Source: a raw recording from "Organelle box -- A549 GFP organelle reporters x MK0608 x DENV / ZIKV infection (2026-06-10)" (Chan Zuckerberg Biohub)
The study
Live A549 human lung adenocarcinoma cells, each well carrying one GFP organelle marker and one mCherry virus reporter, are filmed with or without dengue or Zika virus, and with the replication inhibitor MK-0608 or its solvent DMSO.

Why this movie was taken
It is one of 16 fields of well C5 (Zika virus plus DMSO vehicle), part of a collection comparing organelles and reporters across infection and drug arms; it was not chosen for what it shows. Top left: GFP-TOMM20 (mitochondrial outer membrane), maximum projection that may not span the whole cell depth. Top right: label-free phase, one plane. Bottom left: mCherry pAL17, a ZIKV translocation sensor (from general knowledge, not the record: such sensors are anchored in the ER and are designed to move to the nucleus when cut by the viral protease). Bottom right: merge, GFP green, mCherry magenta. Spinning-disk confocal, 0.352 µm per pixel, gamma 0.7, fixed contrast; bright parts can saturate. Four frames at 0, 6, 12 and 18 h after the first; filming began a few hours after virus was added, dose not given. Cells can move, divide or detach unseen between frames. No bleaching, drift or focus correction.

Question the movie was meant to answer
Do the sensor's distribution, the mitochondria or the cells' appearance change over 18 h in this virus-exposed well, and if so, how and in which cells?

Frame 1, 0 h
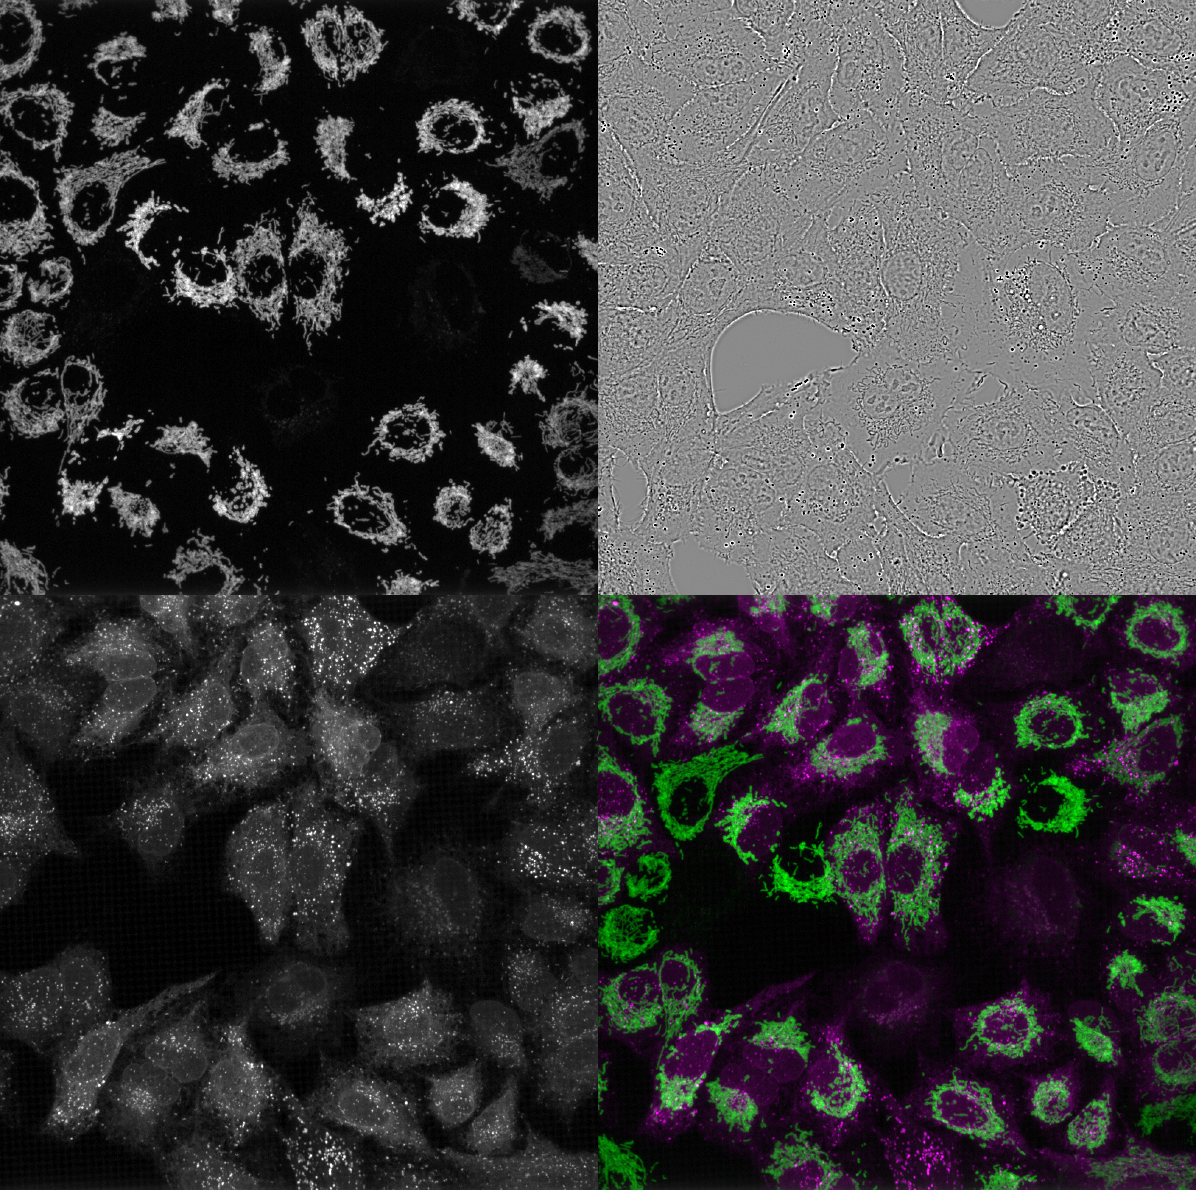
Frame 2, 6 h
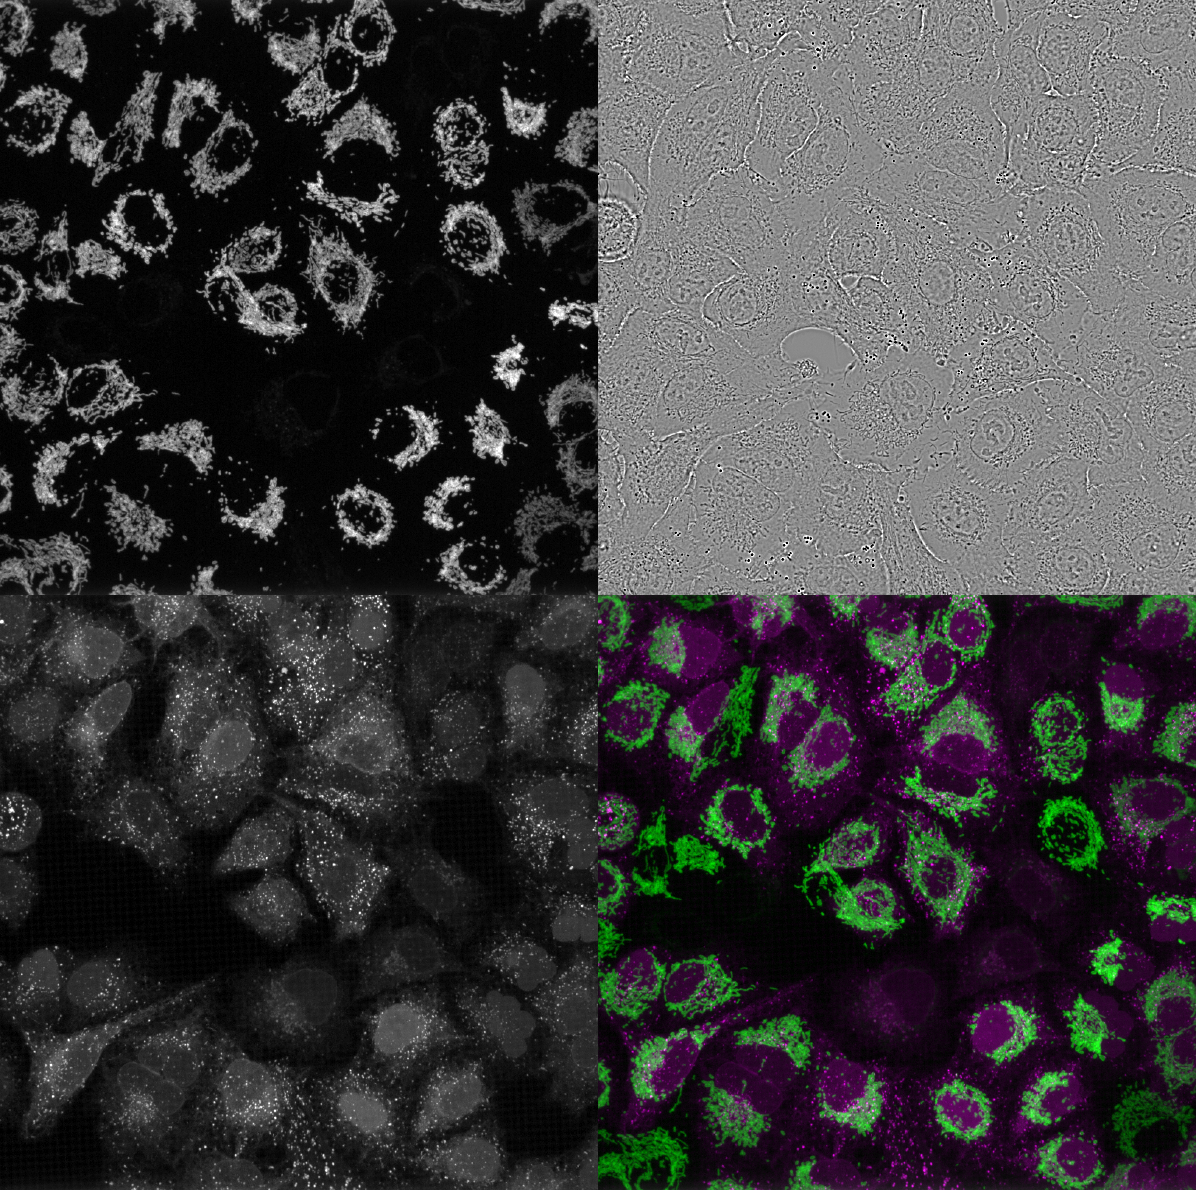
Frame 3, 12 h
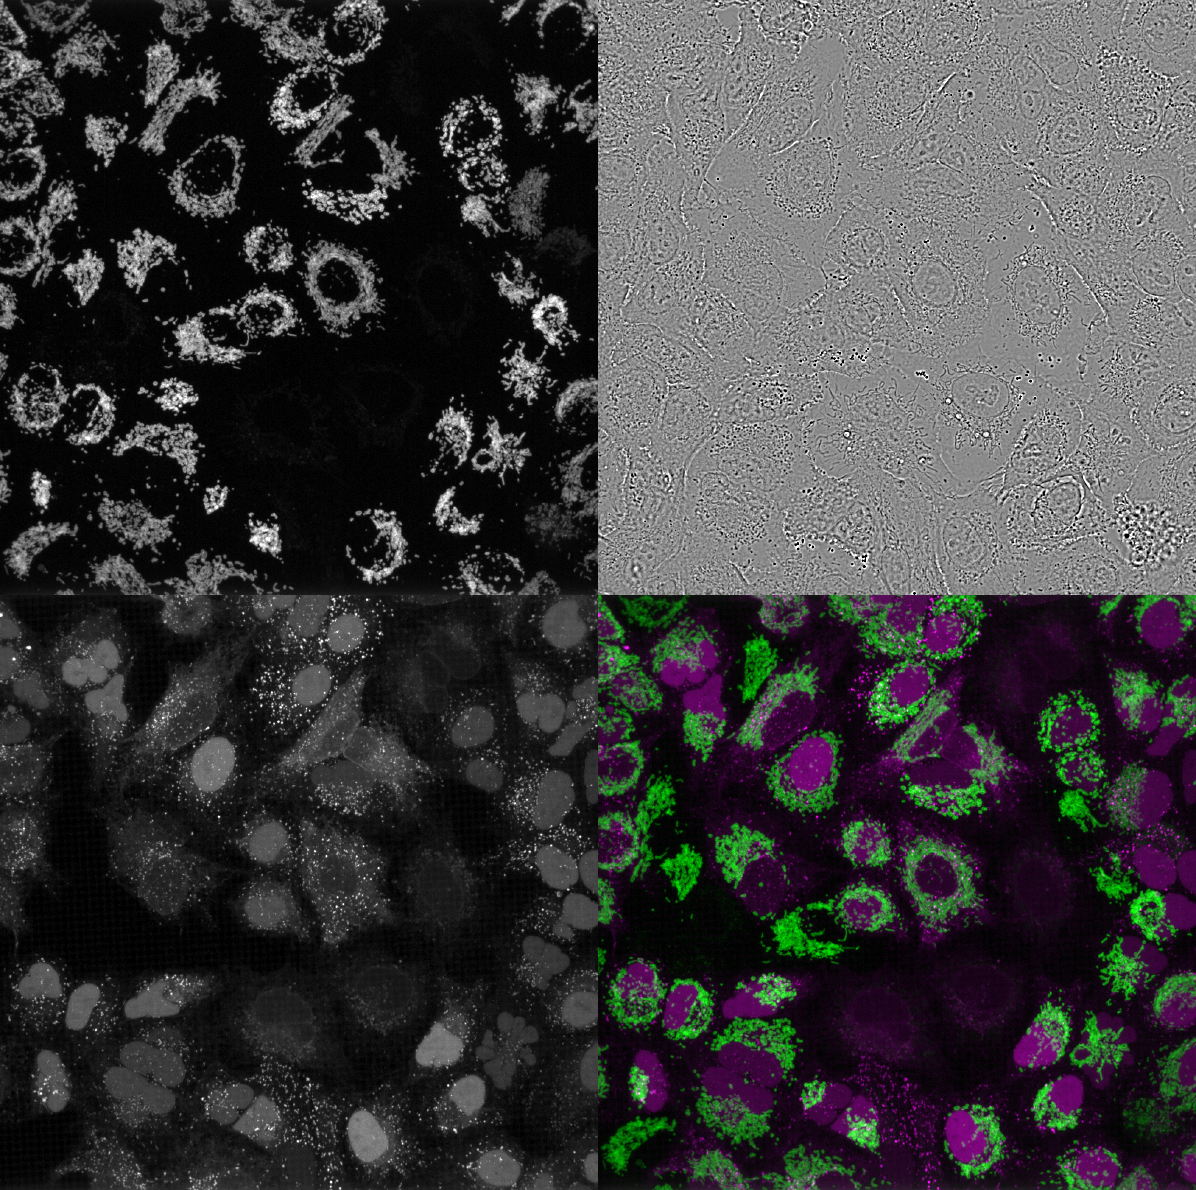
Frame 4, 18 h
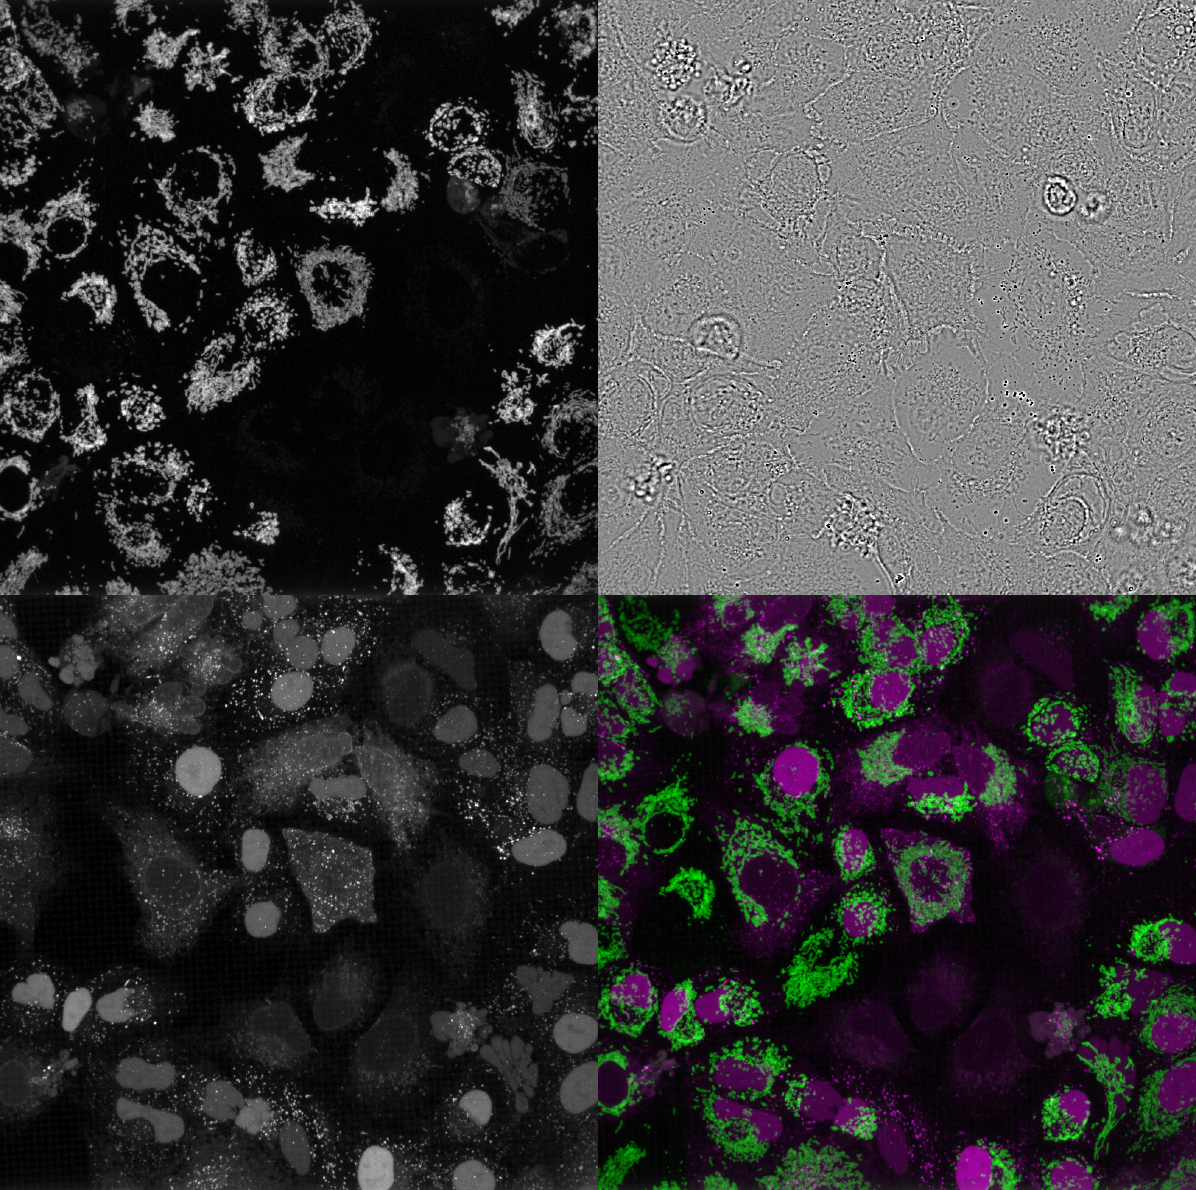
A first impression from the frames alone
One nucleus is progressively remodelled from smooth to lobed, flower and fan, with mitochondria occupying the clefts. The nucleus is smooth at 0 h and lobed at 6 h, when the sensor is only modestly nuclear. At 12 h it has deep petals around a star-like cluster of mitochondria, and at 18 h it is drawn out as a fan. Deformation therefore starts before strong conversion and continues over three intervals. In Zika-infected glioblastoma cells, compacted ER beside the nucleus makes it bean-shaped (cited in the notes). A radially lobed nucleus around a mitochondria-filled centre is more extreme and suggests pushing or pulling from one focus, such as a perinuclear replication zone, a cytoskeletal cage or the centrosome. Mitotic slippage, an existing cancer-cell nuclear defect or overlapping cells could give a similar outline. Identity across the 6 h gaps is probable, not proven.

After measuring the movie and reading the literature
Infected cell's nucleus folds into a flower
In one lung cancer cell in a Zika-exposed dish, the nucleus goes from shallowly lobed to a deep flower and then a fan within 12 hours, with mitochondria lying between its petals as seen from above; why this happens was not tested.

What could not be tested comes first. Nothing here labels virus, centrosome, microtubules or lamina, frames are 6 h apart, and no measurement gave a fair count of lobed nuclei in uninfected cells. Cause and mechanism are therefore open.

What is seen is one striking cell. Its nucleus has a smooth visible edge at 0 h, though mitochondria hide the rest; shallow lobes at 6 h; a flower at 12 h; and a fan at 18 h. Solidity falls from 0.87-0.81 to 0.80-0.61 between 6 and 12 h, then does not clearly fall further (0.79-0.71). Mitochondrial signal in the concavities is about twice that over the nucleus, and none of 33 rotated outlines matched it at any time. That test shows off-centre or hub-like mitochondria rather than proving that each cleft is filled. The claim that deformation precedes sensor conversion is not supported: the sensor is already partly nuclear at 6 h.

Of four deeply lobed cells viewed over time in three infected fields, only this one shows the sequence clearly. One of the others had several nuclear bodies at 0 h and another may follow a division. Deeply lobed nuclei appear in both other infected DMSO fields, and I saw none in two uninfected fields, where bean shapes do occur. The scoring was by eye, all infected DMSO fields share one well, and nuclei are easier to see once converted. Mild lobing in the drug-treated infected field coincides with late conversion, so it is confounded in the same way. Automatic segmentation gave no support; taken literally, its uninfected values were no smoother than infected ones, but its masks were not nuclei there.

Projection matters. GFP is a maximum projection, and the sensor's projection is not stated, so mitochondria 'in' clefts may lie above or below the nucleus, and overlapping nuclear folds could look like petals. Projection alone is unlikely to make three successive consistent outlines. Four-frame sampling could hide a division. Gamma and fixed contrast do not create the outline, and the nucleus is not saturated.

The nearest paper opened, PMC8699624, reports a bean-like nucleus beside the Zika viroplasm and centrosome. In A549, replication vesicles gather at the microtubule-organising centre (PMC13288479). In uninfected HL-60 cells, lobulation needs microtubules (PMC516025). What is left as new is the many-petalled degree, followed in one living cell. Folding around a replication zone is my best guess (about 50%); failed mitosis or a pre-existing defect, and early death, remain live rivals. Ten-minute filming of all arms with a nuclear dye, scored blind, would decide.

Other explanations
1. Failed mitosis or slippage between 0 and 6 h, or a pre-existing lobed or multinucleate cancer-cell nucleus: about 27%. For: 1 of the 3 other lobed cells was multi-bodied at 0 h, another may follow a division, and the target's 0 h outline is partly hidden. Against, in the target: lobes deepen after 6 h and projected area falls. Projected area does not measure DNA content.

2. Early apoptosis or nuclear fragmentation: about 15%. For: blebbing cells adjoin the target at 18 h; fragments and nuclear blebs occur in these fields; projected area shrinks from 329 to 269 µm2. Against: lobes are smooth and mostly joined, mitochondria are filamentous, and the cell is not rounded at 18 h.

3. Overlapping cells in projection or mistaken identity: about 8%. Against: even sensor level and consistent 6, 12 and 18 h shapes.

Lamina weakening by viral protease, letting ordinary microtubule tension fold the nucleus, is a version of the main explanation and cannot be separated here.

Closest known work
Nearest: PMC8699624 (opened, passages). Zika in SNB19 astrocytoma cells: ER condenses into a toroidal viroplasm around the centrosome and microtubules, and the nucleus is "typically distorted into a concave 'bean-like' shape" beside it by 24 h. Same: nuclear concavity beside a perinuclear organelle cluster. Left as new: multiple petals, and following one living cell as they deepen. Its authors saw the viroplasm; this movie does not.

PMC13288479 (opened, passages): West Nile and Zika in A549. Replication vesicles cluster at the MTOC in a vimentin cage; mitochondria condense there in West Nile-infected cells. No lobed nuclei in the passages returned.

PMC7354628 (opened, passages): cites kidney-shaped nuclei (Cortese 2017) and NS3-lamin association with nuclear "extrusion sites" (Hou 2017). Neither cited paper was opened, and extrusion sites could resemble lobes.

PMC13517270 (opened, passages): NS3 alone builds a compartment-like structure at the nuclear periphery; no lobing in the passages.

PMC8435300 (opened, passages): glioblastoma viral factories, surrounded by mitochondria in one line; no bean nucleus in the passages.

PMC516025 (opened, passages): uninfected HL-60; nocodazole prevents and taxol induces nuclear lobulation. A possible mechanism, not infection.

PMC12968617 and PMC5303270 (opened): no match for the nuclear-shape words searched.

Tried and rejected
Tests needed but not run: dense filming, blind per-cell counts with a nuclear dye, virus, centrosome and lamin labels (not in the data); an insertion test of whether a lobed outline would be detected in uninfected images (not done, calls exhausted).

Automatic segmentation across arms outlined puncta and cytoplasm in unconverted cells and gave no evidence for an arm difference. A check gave mock medians at 18 h of 0.76-0.77 against 0.89-0.94 in infected DMSO fields, which taken literally runs against the finding; the overlays show the mock masks are not nuclei. A check at 18 h, solidity below 0.88: main 11/29, C_5_4 12/42, C_5_15 21/42, Zika+MK-0608 3/14, mock 4/5 and 2/2; the mock objects passing its filter were few, and its masks were not overlaid. A check medians were 0.895, 0.936, 0.888 and, in the MK-0608 field, 0.815 (lower than infected DMSO, against the reading); many MK-0608 masks are puncta, and the target's own clefts were filled (0.85). Brightness/solidity correlations (0.62, 0.33, 0.31, 0.25) are rejected for the same reason. Solidity at 0 h in the target is rejected because the mask included the cell body.

